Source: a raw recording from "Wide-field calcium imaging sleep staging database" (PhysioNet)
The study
A collection of GCaMP recordings from 12 mice at 16.81 Hz, in 10 s epochs scored by the authors as wake, NREM sleep, REM sleep or artefact; the database title indicates sleep staging as its purpose.

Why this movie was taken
It is one recording of many, from mouse Ms8. This minute was selected to hold a change of scored state if there was one, not for what the images show, so it may be uneventful. Authors' scores: awake 0-10 s, NREM sleep 10-30 s, awake 30-60 s. No stimulus or treatment is mentioned, and the exact genotype is not given. It is live widefield imaging of the whole dorsal cortex in a single view, front apparently up; single cells are not resolved. Grey level shows processed GCaMP signal (calcium): mid-grey is baseline, white +2.8%, black -2.8%; outside the brain is also black. One contrast is used throughout, set for this movie alone. The whole-brain mean appears to have been removed, so shared slow waves are hidden and regions can look opposed. The 504 frames cover 0-60 s (about 0.12 s apart), each the mean of 2 and enlarged 4-fold. Scale not recorded.

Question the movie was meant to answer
How does the spatial pattern of cortical calcium signal vary over this minute, and does it differ between epochs scored as wake and as NREM sleep?

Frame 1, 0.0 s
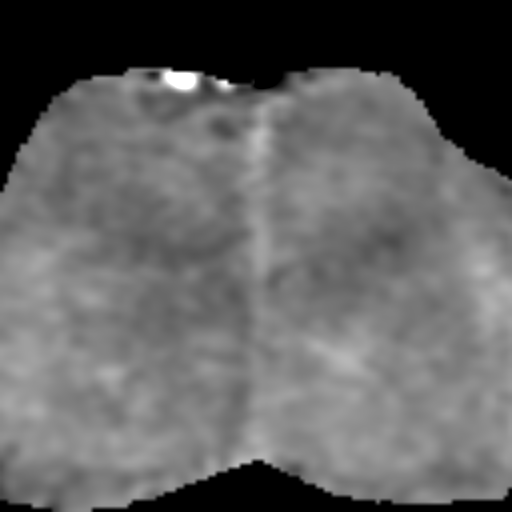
The dorsal cortex of both hemispheres is in a quiet, weakly patterned state in this first frame, within an epoch the authors score as awake. GCaMP brightens when calcium enters active cells, so each patch pools spiking and synaptic activity from many cells, probably mostly excitatory neurons, though the genotype is not given. Motor areas lie toward the front, somatosensory cortex centrally and laterally, retrosplenial cortex beside the midline further back, and visual cortex behind. Callosal fibres and shared thalamic and neuromodulatory input normally make matching areas of the two hemispheres rise and fall together.

In other work, waking acetylcholine and noradrenaline keep cortical neurons depolarised and their activity varied, whereas in NREM sleep their withdrawal lets populations alternate between active and silent states as slow waves. The minute tests whether that shift changes the spatial pattern. Because the brain-wide mean appears to have been removed, only regional departures from it remain.

Here calcium is slightly below that mean in central cortex on both sides, roughly mirrored, and slightly above it laterally and in parts of posterior cortex, with no strong focus. The midline strip probably reflects the sagittal sinus, and the saturated frontal spot an edge or vessel effect, rather than neuronal firing.

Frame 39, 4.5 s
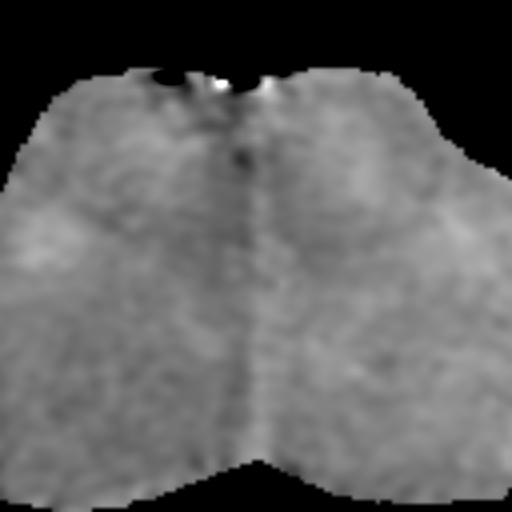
The awake cortex moves from a central dip to weak, roughly mirrored activity in lateral and frontal areas, which fits the varied, local processing expected of waking. The central calcium deficit, about 0.5% at the start, is gone on the right by about 2 s but lingers at roughly 0.2% on the left. Lateral cortex starts slightly raised on both sides; the left falls to near the brain mean by about 2 s, and both sides then rise to a peak near 4.3-4.5 s, more compact on the left and probably in face somatosensory territory. Right motor cortex is slightly raised from about 2 s, and the left joins by 4.5 s. Paired activation would fit callosal coupling and shared thalamic drive, perhaps with small face movements, but no behaviour is recorded here.

Posterior cortex settles slightly lower on the left than the right from about 2 s. That could be a real hemispheric difference, residual blood-volume signal, or uneven optics.

The frontal edge spots flip between extremes within a second while nearby cortex barely changes, which supports a vessel or edge origin. With the brain-wide mean removed, any shared rise or fall stays hidden.

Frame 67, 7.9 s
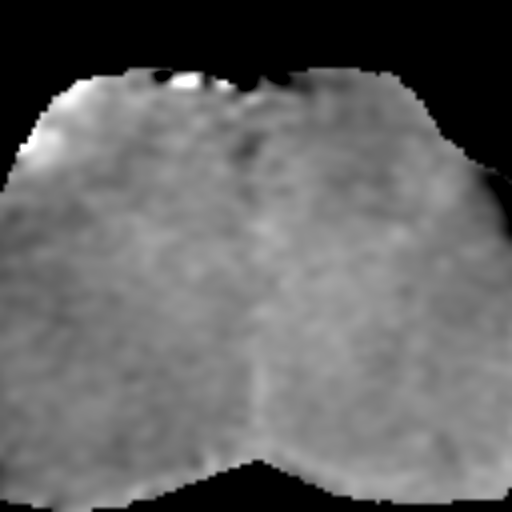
The mouse probably moves at about 4.7-5.1 s, as motor cortex slips below the brain mean and central somatosensory cortex behind it rises. The left frontolateral rim brightens within about 0.2 s, the rear margin swings from dark to bright, and a thin dark arc appears between frontal and central cortex at 4.8 s, sharpest on the right. Changes this abrupt at edges and along one thin line are not neuronal; the arc's course fits the coronal suture, if imaging was through skull.

Meanwhile right central calcium rises to about 0.5% above the mean at 4.8 s, and motor cortex falls to about 0.4% below it on the left but only 0.1% on the right. The contrast is still present at 5.6 s and has largely dissolved by 6.2 s. Sensory feedback and motor-related drive during a body movement would fit, but displacement could itself shift these values, and mean removal could turn a central rise into a motor dip, so this is not a clean switch between networks.

By 7.9 s medial central cortex is raised on both sides, more on the right, and lateral cortex is lower. The left frontolateral rim again reaches the bright limit as the right lateral rim reaches the dark limit, suggesting a second movement, so the late pattern is weak evidence about neurons.

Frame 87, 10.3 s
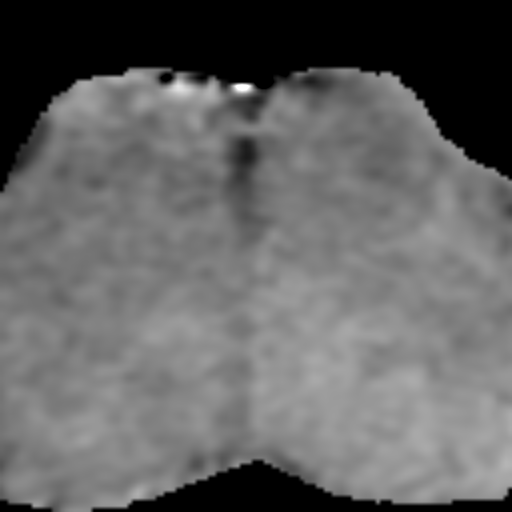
Posterior cortex becomes relatively more active than frontal cortex as the scored state passes from wake to NREM at 10 s and the animal grows still. The rise is clearest on the right from about 9.4 s, with the left joining weakly by 10.3 s. This could be activity shifting toward parietal and visual networks, but it is small, and 0.3 s of scored NREM cannot show a sleep effect: scores cover 10 s blocks, so 10 s need not be the moment of falling asleep.

Movement continues until about 8.7 s. A thin arc crosses both hemispheres and the midline behind frontal cortex, bright at 8.6 s, dark about 0.1 s later, and almost gone by 8.8 s. That reversal is far too fast for calcium or blood volume, and its course fits the coronal suture displaced by the movement. The left rim then falls from bright to dark by 9.3 s, after which the brain's edges stay nearly steady, as expected of an animal that has stopped moving, whether resting or asleep.

The frontal midline darkens sharply by 10.3 s, and the posterior midline changes much less. The sagittal sinus and its blood probably explain this better than neurons.

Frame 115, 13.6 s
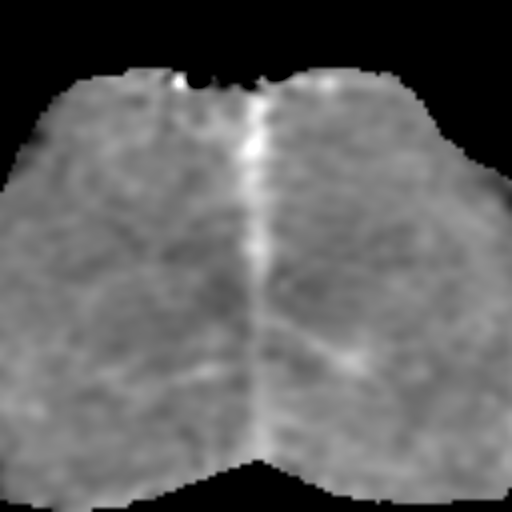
Posterior cortex becomes active in separate pulses, not one steady rise, during the first seconds of scored NREM. Right visual cortex climbs to about 1.1% above the brain mean by 10.7 s while motor cortex on both sides falls about 0.5% below it; by 11.2 s the contrast has nearly collapsed. It returns within about 0.3 s, fluctuates through 12.2 s with right visual cortex peaking near 1.2%, then drops steeply within about 0.1 s. The left follows at less than half the size. The first pulse lasts about 0.4 s. In rat slow-wave sleep, active and silent states average 0.45 and 0.28 s (PMC7900541), so regional slow-wave active states are a plausible reading. The edges stay still, which argues against movement. However, slow waves also occur in resting wakefulness (PMC5401891), and mean removal may create part of the front-back opposition.

By 12.5-13.0 s the rise shrinks to a focus in right parietal or anterior visual cortex, with a fainter left partner. The frontal midline swings from dark at 11.0 s to bright by 12.6-12.8 s and brightest at 13.6 s, about two seconds after the main pulses. The right focus then becomes the end of a thin line reaching the midline, with a shorter left streak. This looks like veins draining into the sagittal sinus, so blood volume or imperfect haemoglobin correction probably dominates this late pattern.

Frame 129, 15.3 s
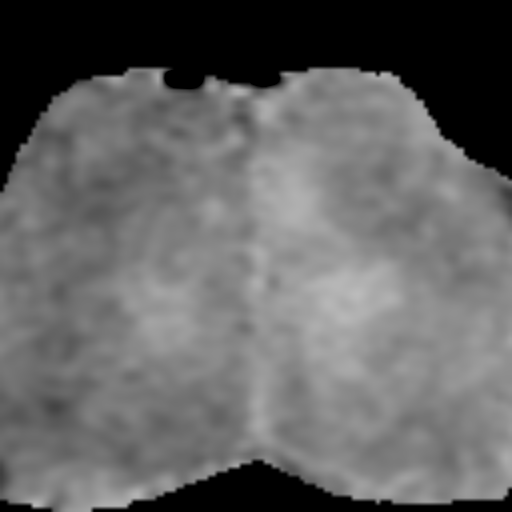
Central cortex swings from below to above the brain mean as the vascular pattern fades. At 13.6-13.8 s, medial central areas on both sides are slightly low. By 15.0 s the right side has risen, with the left weaker, and at 15.3 s both hold broad patches, probably in limb somatosensory and neighbouring parietal cortex. Right medial frontal cortex, probably secondary motor, joins only at 15.3 s, without a clear left partner.

These patches are diffuse and do not follow vessels, so they are better candidates for neuronal calcium than the earlier streaks. Loosely mirrored recruitment within about half a second could be a regional slow-wave active state in NREM, but waking cortex can do the same, and one event cannot separate them. Left lateral and posterior cortex sits low from about 14.4-14.7 s, which mean removal may exaggerate.

The sinus signal weakens unevenly, and the paired streaks are mostly gone by 15.0 s. The right focus fades along with its streak, supporting a largely venous origin.

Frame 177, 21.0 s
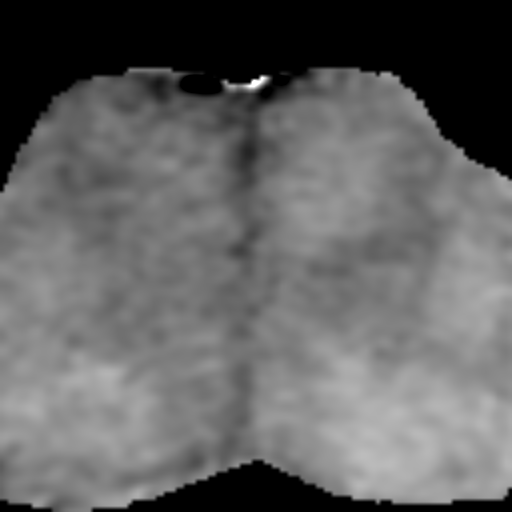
Central cortex is recruited a second time, now with motor cortex, before posterior cortex on both sides becomes relatively active. The patches peak at about 15.4 s and have largely faded by 16.8 s. Motor cortex on both sides then rises at 17.1 s, and central cortex follows, strongest on the right at 18.0 s; left motor cortex drops out by 18.3 s and the right fades more slowly. Cortex is nearly even by 20.0 s. These are two bouts of roughly a second each, not one three-second state, so regional slow-wave active states remain possible, although wakeful processing could produce the same.

By 21.0 s, after about half a second of rise, visual and neighbouring parietal cortex is clearly raised, more strongly on the right, and right lateral cortex is also raised. Right central cortex, probably somatosensory, falls below the mean. The broad, paired rise fits coordinated thalamic and callosal drive, possibly a regional slow-wave active state, and mean removal may deepen the central dip. It repeats the posterior pulses of 10.7-12.2 s, with the edges again steady, so movement is unlikely.

The frontal midline has been dark since about 18 s and the posterior midline since about 20 s, both before the posterior rise, so the darkening is not simply caused by it.

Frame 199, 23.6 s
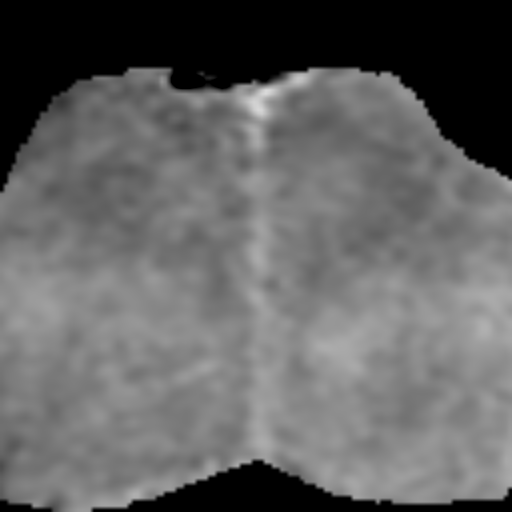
Posterior and motor cortex now alternate in sub-second pulses during scored NREM. The posterior activation of 21.0 s weakens by 21.2 s, then returns more widely at 21.5 s as motor areas on both sides fall about 0.8% below the brain mean; the contrast is nearly gone by 21.7-21.9 s. Right medial motor cortex then forms a focus by 21.9-22.3 s, with a faint left partner, and lateral somatosensory cortex is raised on both sides. The focus fades by 22.5 s, returns at 23.1 s, then gives way to another, milder motor dip, deeper on the left.

Posterior pulses half a second apart would fit slow or delta waves, with populations alternating between active and silent states, although a few cycles do not establish a rhythm and mean removal may exaggerate the opposition. The brain's edges stay still throughout. The motor dip at 4.8-5.6 s looked similar but came with movement, so it is a poor match for these events.

The frontal midline is dark with motor cortex both low (21.5 s) and raised (22.3 s), so its darkness does not track motor activity. The right parietal streak at 22.3 and 23.1 s is probably a vessel.

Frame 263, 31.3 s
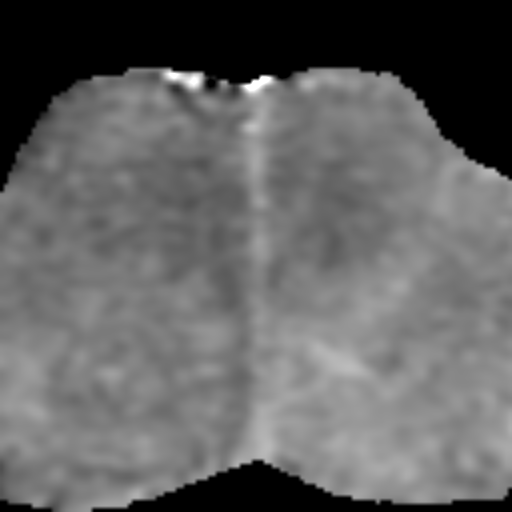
Motor and posterior cortex trade relative activity through the end of scored NREM, with two strong motor dips on either side of the 30 s boundary. A right medial motor focus appears at 23.9 s; by 24.9 s motor cortex is mildly low and lateral somatosensory cortex raised. By 26.1 s left frontal cortex is above the mean and visual cortex below it, deepest on the left. From 28.7 to 29.0 s two mirrored motor areas fall about 0.8% below the mean while right visual cortex rises to about 1%, and the contrast vanishes between 29.0 and 29.2 s. It returns from 30.1 s and peaks at 30.4 s, motor cortex 0.7-0.8% low and visual cortex raised on both sides, more on the right.

The first event lasts about half a second. The dips are broad, do not follow vessels and occur while the edges are still, so paired regional slow-wave silent states are plausible, although mean removal may deepen them. Because the same pattern recurs 0.4 s into scored wake, the 30 s boundary marks no change here; scores cover 10 s blocks, and the cortex may have stayed in a sleep-like state slightly longer. Arousal across the whole cortex would be hidden.

Right motor cortex recovers more slowly, and a milder medial dip remains at 31.3 s. The sinus brightens after the first event, near 29.2-29.7 s, and the recurring right parietal streak is probably a vein.

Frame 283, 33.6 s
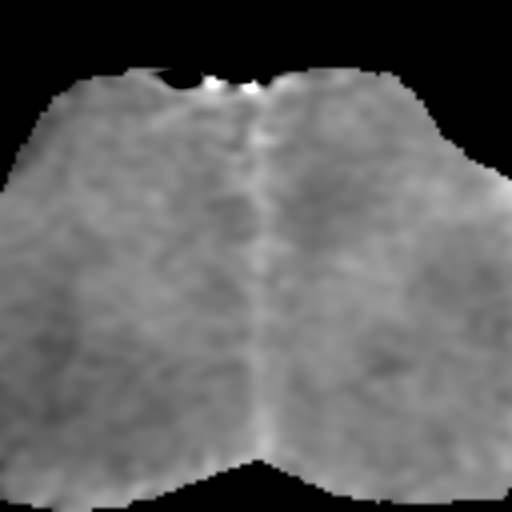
Right motor cortex becomes the quietest region relative to the brain mean early in scored wake, while left motor cortex recovers. Both sides are slightly low at 31.3 s. By 32.1-32.4 s the right has deepened into a rounded patch and left frontal cortex is near or above the mean. The patch holds through 32.8 s and is faint by 33.6 s. A dip lasting over a second is long for one slow-wave silent state, and the loss of mirror symmetry would fit hemispheres working more independently in wake, but this is a guess, and a lingering local sleep-like dip is possible.

Central somatosensory cortex rises behind it, right first at 32.4 s and left by 32.8 s, as lateral cortex falls on both sides. This paired exchange could reflect a shift from face or whisker territory toward limb territory, although mean removal may exaggerate it.

The sinus brightens at 32.1-32.4 s and the parietal streaks then fade, again suggesting a vascular contribution.

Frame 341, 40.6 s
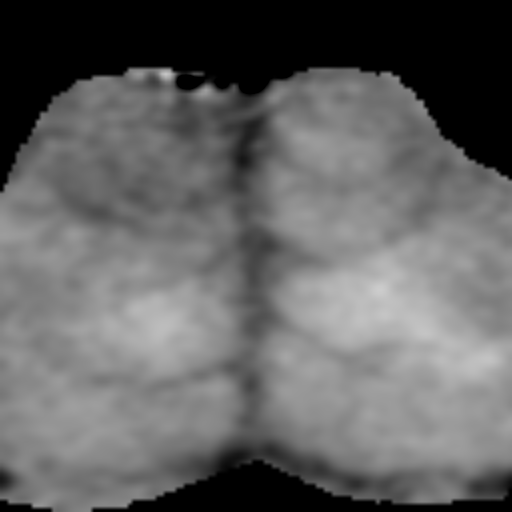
The animal probably starts to move at about 40.0 s, ten seconds after the scored return to wake, and cortex on both sides changes with it. Until then the pattern shifts slowly. The right motor dip shrinks to a small patch by 34.8 s and is gone by 35.9 s, when frontolateral cortex, probably orofacial and neighbouring motor territory, is raised on both sides, more on the right, as again at 39.4 s. Left posterior cortex stays about 0.3-0.5% low. The brain's edges remain as still as in scored NREM; head-fixed mice often doze during quiet rest (PMC7758068), so this stretch need not be full alertness.

From 40.0 s the edges begin to jump, for the first time since 8.7 s. Right central somatosensory cortex climbs to about 0.8% by 40.3 s, the left joins by 40.6 s, parietal and visual cortex rise on both sides, and left motor cortex falls about 0.6% below the mean. Sensory feedback from movement and an arousal-related rise would fit.

At 40.6 s a thin dark arc reappears along the probable coronal suture, and the sagittal sinus, its side veins and the rear margin darken together. This resembles the earlier movement pattern, so displacement probably shapes the sharp lines. The cortical rise began about half a second before them and is broad, which makes it harder to dismiss as displacement alone. A hidden brain-wide calcium rise could also push vessels below the subtracted mean.

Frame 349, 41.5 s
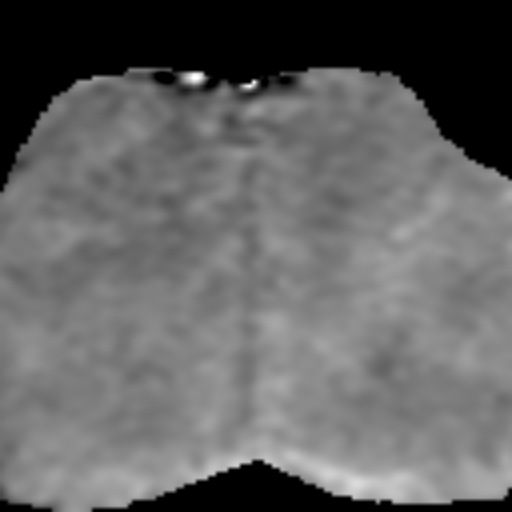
Central and parietal cortex loses its relative activation over about a second while movement continues, then settles toward an even, weakly patterned state in scored wake. The fall is not smooth: right central calcium dips from about 0.8% to 0.55% between 40.6 and 40.7 s, rebounds to 0.65% at 40.8 s, then declines to about 0.3% by 41.2-41.4 s and half that by 41.5 s. The left falls to the mean sooner. Left frontal cortex stays 0.3-0.55% low until 41.4 s and nearly blends in at 41.5 s. A brief volley of firing followed by calcium clearance would fit the overall decay.

The dip and rebound have another source. The rear margin and rear sinus lighten at 40.7 s and darken again at 40.8 s, when the probable coronal suture and side veins are again sharp. Cortex and skull landmarks shifting together within 0.1 s point to movement, which therefore modulates the apparent cortical signal as well. A hidden shared calcium rise could contribute but would not explain the reversal of the edges.

The sagittal sinus is darkest frontally at 40.9 s and back near the mean by 41.5 s. The rear margin flips from dark to bright between 41.4 and 41.5 s, too abruptly for vessel dilation, again favouring movement.

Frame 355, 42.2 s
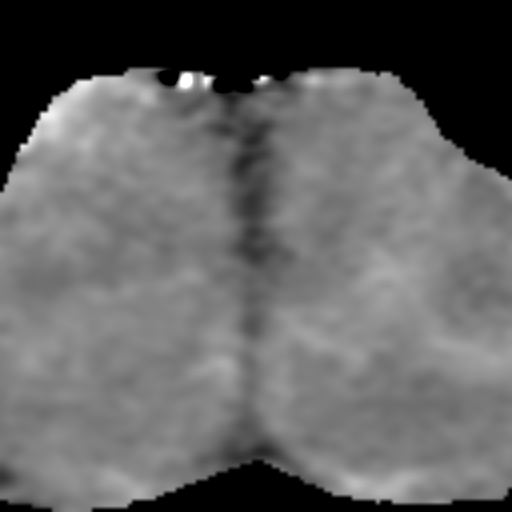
Right central somatosensory and neighbouring parietal cortex holds a weak relative activation during scored wake while the animal probably keeps moving. The patch appears at 41.6 s, nearly vanishes at 41.7 s, and at 41.9-42.1 s is about 0.4% above the mean, a diffuse band reaching toward lateral cortex, before it halves by 42.2 s. The left counterpart is fainter and peaks at 42.1 s. Sensory processing during movement could recruit it, but the flicker shows that displacement alters its apparent size.

The larger change is probably not neuronal. The rear margin is bright at 41.7 s and dark by 42.0-42.1 s; at 42.1 s the sagittal sinus and its rear junction darken, the probable coronal suture reappears as a dark arc, and the left frontolateral rim jumps from dark to very bright within about 0.2 s and stays bright. Movement that leaves the brain or skull slightly displaced would explain such a step. Breathing or an undersampled heartbeat is unlikely to drive the rear-margin reversals, because both are continuous and the margin was steady from about 9 to 40 s.

Hidden shared activation is less likely, because thin streaks beside the posterior midline, probably side veins, are bright at 42.2 s while the sinus is dark.

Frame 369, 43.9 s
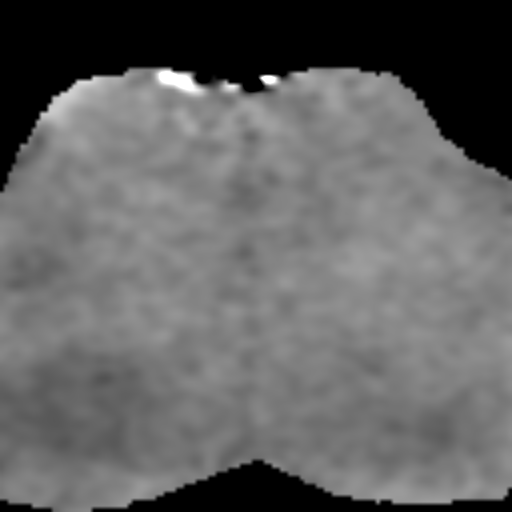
Visual and neighbouring posterior cortex on both sides slips below the brain mean in scored wake, while right somatosensory cortex stays mildly active and the movement subsides. The posterior dip is broad and roughly paired from about 42.5 s. By 43.9 s it is deepest on the left, with a smaller spot in right lateral visual cortex. It lasts over a second, which is long for one slow-wave silent state, so a slower fall in visual network drive is likelier. Residual blood-volume signal could contribute, and mean removal may deepen the dip.

Left posterior cortex had been lower than right almost continuously from about 2 to 40 s, yet the two sides nearly match at 42-43 s. A standing offset that disappears during movement could be optical or vascular as easily as neuronal.

The right central patch is clear again at 42.5-43.1 s and only then spreads out and fades. That persistence, after the edges have steadied, suggests sustained local processing more than a brief volley.

The sagittal sinus loses most of its darkness by 42.5 s, with a weak frontal return at 43.7 s, and the side-vein streaks vanish too. Such quick reversal again favours movement or blood over neurons.

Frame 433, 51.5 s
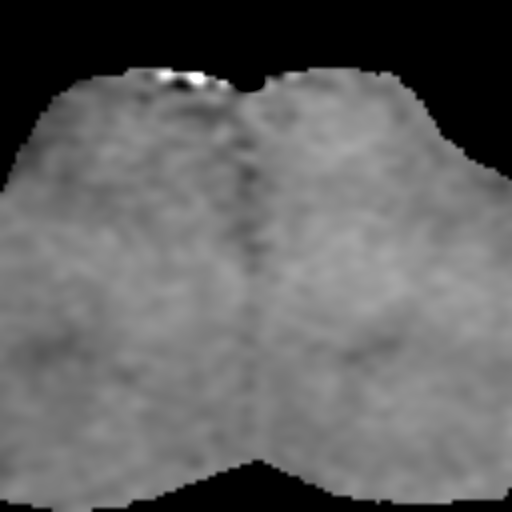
Central and motor cortex on both sides stay relatively active during scored wake, while visual cortex stays low. Right central cortex reaches about 0.8% near 44.5 s, with motor cortex on both sides already raised. Limb somatosensory and neighbouring parietal territory, as I place it, is stronger on the right at 46.4 s and forms mirrored patches of 0.6-0.7% at 47.7 s. By 49.0 s these fall toward the mean while frontolateral cortex rises, most on the right; at 49.5-50.2 s the patches are back with right motor cortex, and only the right side remains clearly raised at 51.5 s. Paired sensory feedback and movement-related drive would fit an alert animal, but no behaviour is recorded.

Visual cortex stays low through about 47 s on the right and nearly 49 s on the left. The dip that began at 42.5 s therefore lasts about six seconds on the left, far too long for a single silent state.

The sagittal sinus lies mostly below the mean here, whereas it was mostly above it from about 24 to 40 s, and posterior side veins show as thin dark lines. A lasting change in blood volume with arousal is plausible, since arterioles dilated in sleep constrict quickly on waking (PMC7758068), but a shifted resting position could also cause it. The sinus also flickers: its frontal signal triples in darkness between 47.7 and 47.8 s with the patches almost unchanged.

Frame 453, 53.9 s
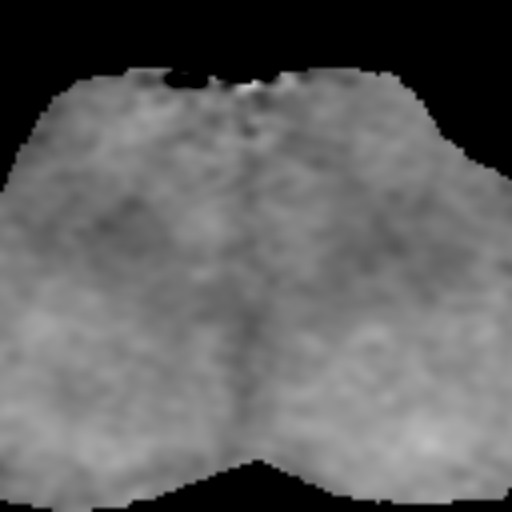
Cortex on both sides passes through several brief, mirrored patterns in scored wake and ends with posterior cortex relatively active. Visual cortex on both sides rises at 52.1-52.2 s, to about 0.6% on the right, for roughly a quarter second, with motor cortex near or below the mean. A band across central and lateral somatosensory cortex follows at 52.4-52.6 s, strongest on the right. Cortex is weakly patterned around 53.1 s. At 53.6-53.7 s paired lateral foci, probably face or whisker territory, appear as motor cortex rises and medial central cortex falls about 0.4% below the mean. By 53.9 s parietal and visual cortex has risen abruptly, most on the right, and motor cortex has dropped back to about the mean or slightly below.

Such quick paired exchanges fit thalamic and callosal drive passing between sensory networks, perhaps a travelling wave, though mean removal could create part of the opposition. The lowest region at 53.9 s lies near the motor-somatosensory boundary and in central cortex, whereas in the events at 21.5, 29.0 and 30.4 s it was motor cortex itself, so this is a related pattern, not the same one.

The sinus darkens with the 52.1 s posterior pulse and again near 53.0 s without one, so blood volume, movement or a hidden shared rise may contribute, but it does not simply follow visual activity.

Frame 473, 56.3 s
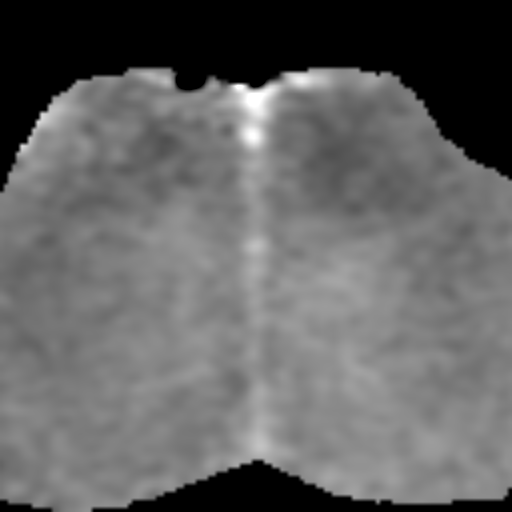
Posterior cortex on both sides is active in pulses, then fades in scored wake as motor cortex becomes the low region. Visual cortex is about 0.6-0.8% above the mean at 54.0 s, halves by 54.4 s, returns to 0.6-0.7% at 54.6 s, drops again by 55.0 s, and then holds a weaker rise of 0.2-0.5% until 56.1 s. At 54.6 s motor cortex dips on both sides, about 0.7% on the left and 0.4% on the right. This is the same motor-low, posterior-high pattern as at 21.5, 29.0 and 30.4 s, so scored wake can produce it too, though more weakly on the right. Motor cortex recovers by 55.0 s; the left then sits low again and the right falls last, to about 0.6% at 56.3 s, with mildly raised central cortex behind it. A passing network imbalance or wave would fit, but mean removal could shape both.

The frontal sinus brightens by 55.3 s while the rear sinus stays near the mean, and diffuse parietal patches narrow into streaks reaching the midline by 55.9 s, repeating 13.0-13.6 s. A blood response a second or two after posterior activity is plausible. The rear sinus brightens only at 56.2-56.3 s, just as the left frontal rim jumps from dark to bright, so movement probably contributes to that last step and to the late right motor dip.

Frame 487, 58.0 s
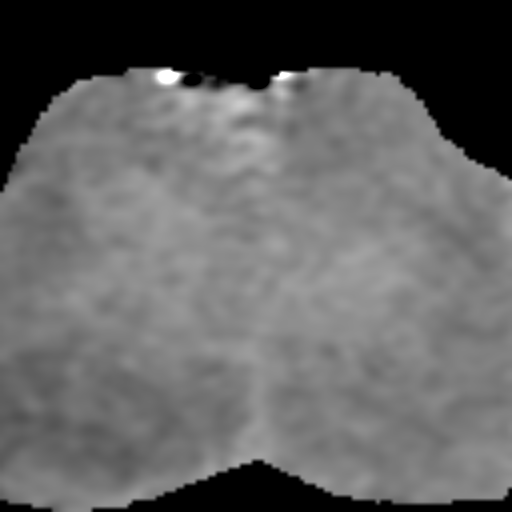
Central cortex on both sides becomes relatively active in scored wake as the motor dip dissolves and left posterior cortex falls below the brain mean. The right motor dip fades by 56.9 s, returns weakly at 57.3-57.4 s and has blended in by 58.0 s. Right central cortex is already mildly raised, and by 57.7 s broad patches, probably limb somatosensory territory, are raised on both sides while two smaller, mirrored lateral areas dip. This resembles the lateral-to-central exchange at 32.4-32.8 s, and the pairing fits shared thalamic and callosal drive, though mean removal may exaggerate the opposition. By 58.0 s the left patch reaches forward toward motor cortex.

Left visual and neighbouring posterior cortex darkens from about 57.1 s and is nearly 0.5% low by 58.0 s, with the right much less affected. The left was also lower through most of the first 40 s, so this looks like a standing left-right offset returning more than a separate event, and it may be neuronal, vascular or optical.

The sagittal sinus dims over about a second and loses its central part by 57.7 s, and the left parietal streak is gone by 56.9 s. Receding blood signal is plausible, but the edges jump slightly at 57.7 s, so a movement contribution remains possible.

